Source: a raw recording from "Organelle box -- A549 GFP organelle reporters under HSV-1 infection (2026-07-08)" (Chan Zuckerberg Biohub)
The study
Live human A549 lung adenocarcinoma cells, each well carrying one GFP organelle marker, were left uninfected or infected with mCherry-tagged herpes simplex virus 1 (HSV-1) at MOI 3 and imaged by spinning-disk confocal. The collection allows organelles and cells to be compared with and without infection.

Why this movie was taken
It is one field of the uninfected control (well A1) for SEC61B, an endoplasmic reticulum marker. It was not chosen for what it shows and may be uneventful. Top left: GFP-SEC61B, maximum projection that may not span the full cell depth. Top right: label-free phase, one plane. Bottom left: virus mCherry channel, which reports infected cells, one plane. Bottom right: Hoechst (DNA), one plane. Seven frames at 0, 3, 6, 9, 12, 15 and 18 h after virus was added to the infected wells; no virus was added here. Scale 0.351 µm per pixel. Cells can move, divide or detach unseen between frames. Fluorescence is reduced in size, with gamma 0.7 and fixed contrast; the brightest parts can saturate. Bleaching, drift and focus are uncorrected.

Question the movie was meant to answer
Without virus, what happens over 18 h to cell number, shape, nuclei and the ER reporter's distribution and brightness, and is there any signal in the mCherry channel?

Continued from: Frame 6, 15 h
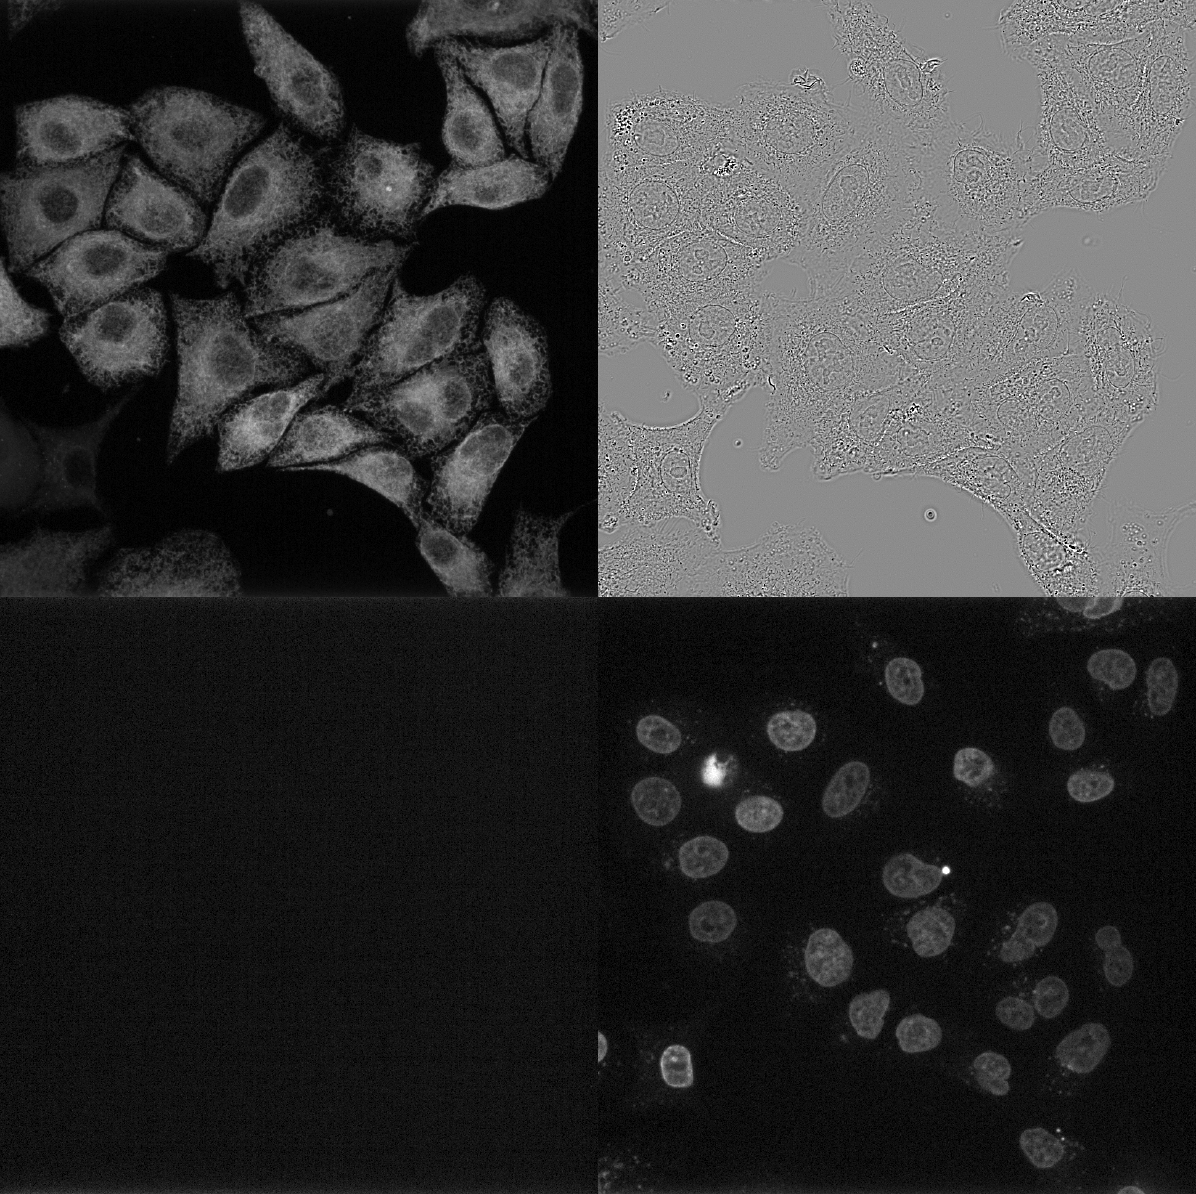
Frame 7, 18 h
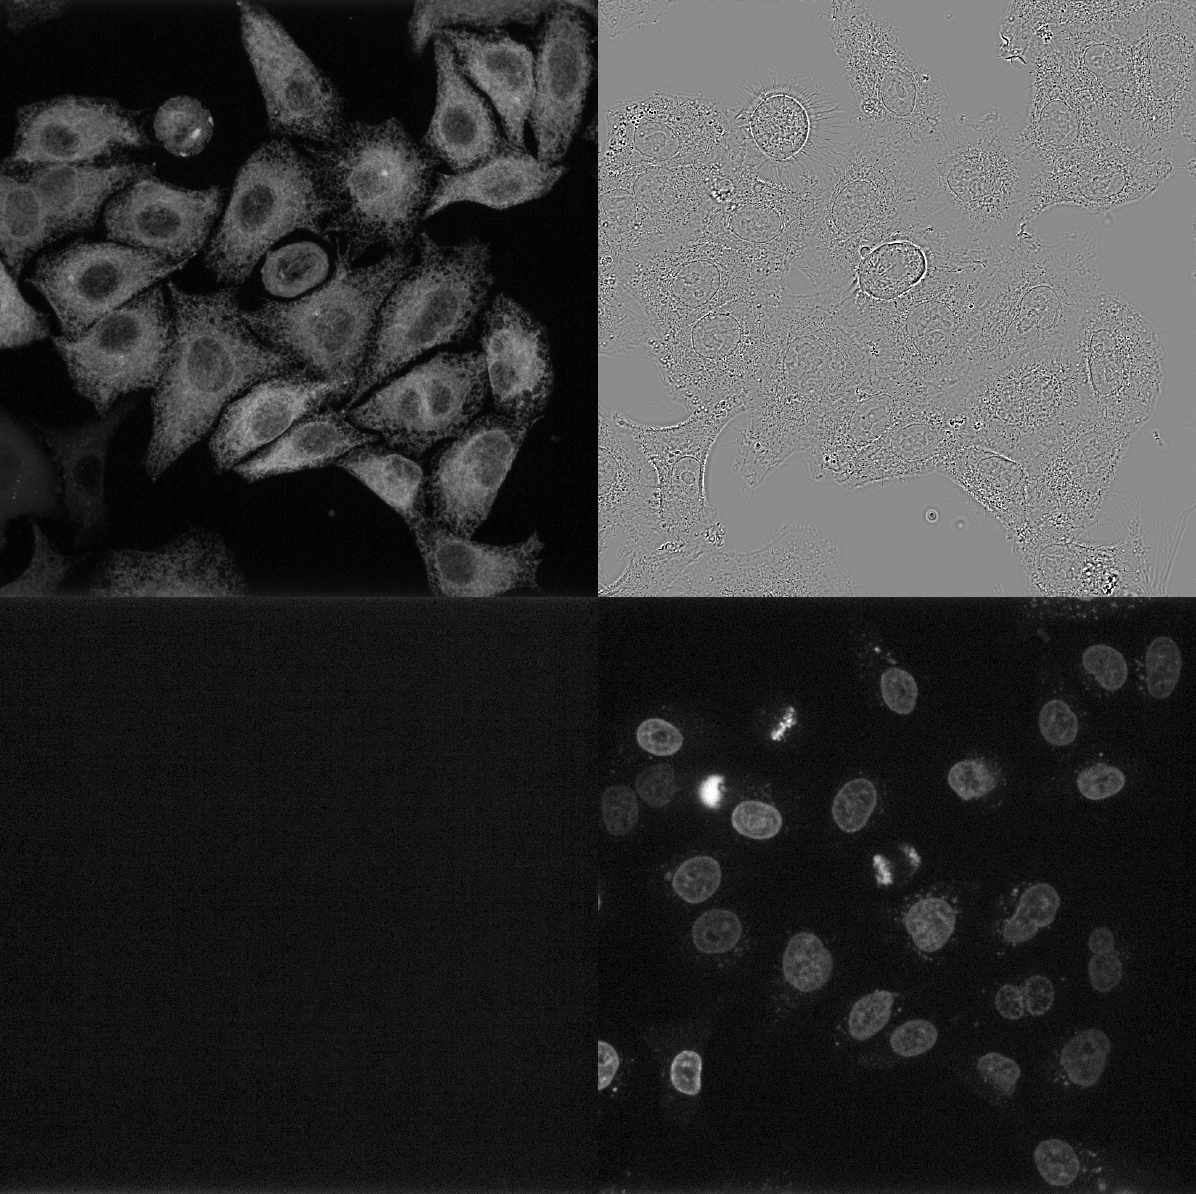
Mitosis, inferred until now, is caught directly in two uninfected cells. The upper cell of the left island has rounded up on retraction fibres, with its chromosomes in a ragged plate, so it is probably at metaphase or still aligning them. In the central island, the cell with the notched nucleus is in anaphase: two Hoechst masses have separated inside an oval cell with no clear furrow yet. Its SEC61B lies mostly outside the chromosomes, as expected in open mitosis, when the nuclear envelope merges into the ER. The metaphase cell has one bright SEC61B patch beside its plate and others at its margin, perhaps stacked or trapped ER. The earlier Hoechst speck is no longer separately visible, leaving its identity unresolved.

At the left edge, two smaller, dim nuclei replace one, each with slightly under half its Hoechst signal, so that cell very probably divided too. No ER boundary separates them, so the daughters may not be fully parted. The lower-right immigrant has moved out of the field, so cell number also falls by emigration. Several right-hand nuclei remain bipartite, so their recovery stalled. Interphase ER remains reticular, and mCherry stays blank through 18 h.

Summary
A549 cells grow as adherent, migratory islands, each cell with a continuous ER that wraps the nucleus and spreads through the cytoplasm as a network marked by GFP-SEC61B. Without virus, these cells kept dividing, spreading and rearranging for 18 h, raising substrate cover from about 34% to 58%. Divisions were mostly inferred from paired, smaller cells: one on the right by 3 h, two at the upper right by 6 h, others at the foot of the central island by 9 and 12 h, and one at the left edge by 18 h. One cell crawled in by 9 h and had left by 18 h. Between 9 and 12 h the apparent binucleate cell became two mononucleate cells. At 15 h recently formed daughters were flattening. At 18 h mitosis was seen directly, as a rounded cell with a chromosome plate and another in anaphase. Interphase ER stayed reticular, while several right-hand nuclei remained bipartite. The bright Hoechst body in the left island was probably dead-cell debris, present from the start. The bright lower-left nucleus only moved in and out of the focal plane, and its cell survived.

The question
The movie answers most of this. Cells with a visible nucleus rose from about 21 at 0 h to 28 at 15 h and 27 at 18 h, approximate because division, immigration and departures mix and some nuclei lie outside the plane. Cells spread, elongated and retracted, and rounded for mitosis (18 h). Most nuclei stayed or became smooth ovals, but lobed or bipartite ones persisted from 0 to 18 h. SEC61B stayed perinuclear and reticular and varied between cells. Its mean signal per covered area fell by about a fifth, as in two other uninfected fields, while the field total rose by about 30% with spreading and growth. Thinning and bleaching cannot be separated here. The clearest answer is mCherry: no cell-shaped signal in any frame, whereas an infected field shows many labelled cells by 9 to 12 h. One field cannot represent all controls.

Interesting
1. *Persistent bipartite nuclei.* The right-hand cluster's nuclei partly consolidated by 9 h, then stalled through 18 h. This could reflect faulty chromosome segregation followed by incomplete nuclear fusion or reshaping. Another uninfected well also has multilobed nuclei at 0 h, so they need neither virus nor the time-lapse itself. Persistence is clear, cause uncertain. Strong illumination can disturb mitosis in other human cells (PMC10620154), so an unstained, unilluminated control would help, with lamin and centromere labelling and minute-scale 3D imaging.

2. *Separation of the binucleate cell (9 to 12 h).* It may have completed a tetraploid mitosis or split without one. It could also have been two cells with an unseen boundary. Confidence in any route is low. A membrane marker, DNA-content measurement and frequent imaging would separate them.

3. *Bright SEC61B foci.* One cell had a juxtanuclear spot from 0 to 18 h, faint at 3 h and largest at 6 h, and the metaphase cell had bright patches. Both could be stacked ER or reporter aggregates. Weak attraction between fluorescent tags on ER proteins has been proposed to stack ER, but a monomeric tag did not prevent stacking by calnexin (PMC2737311). Persistence is fairly certain, identity is not. Correlative electron microscopy, untagged ER staining and a monomeric tag would help.

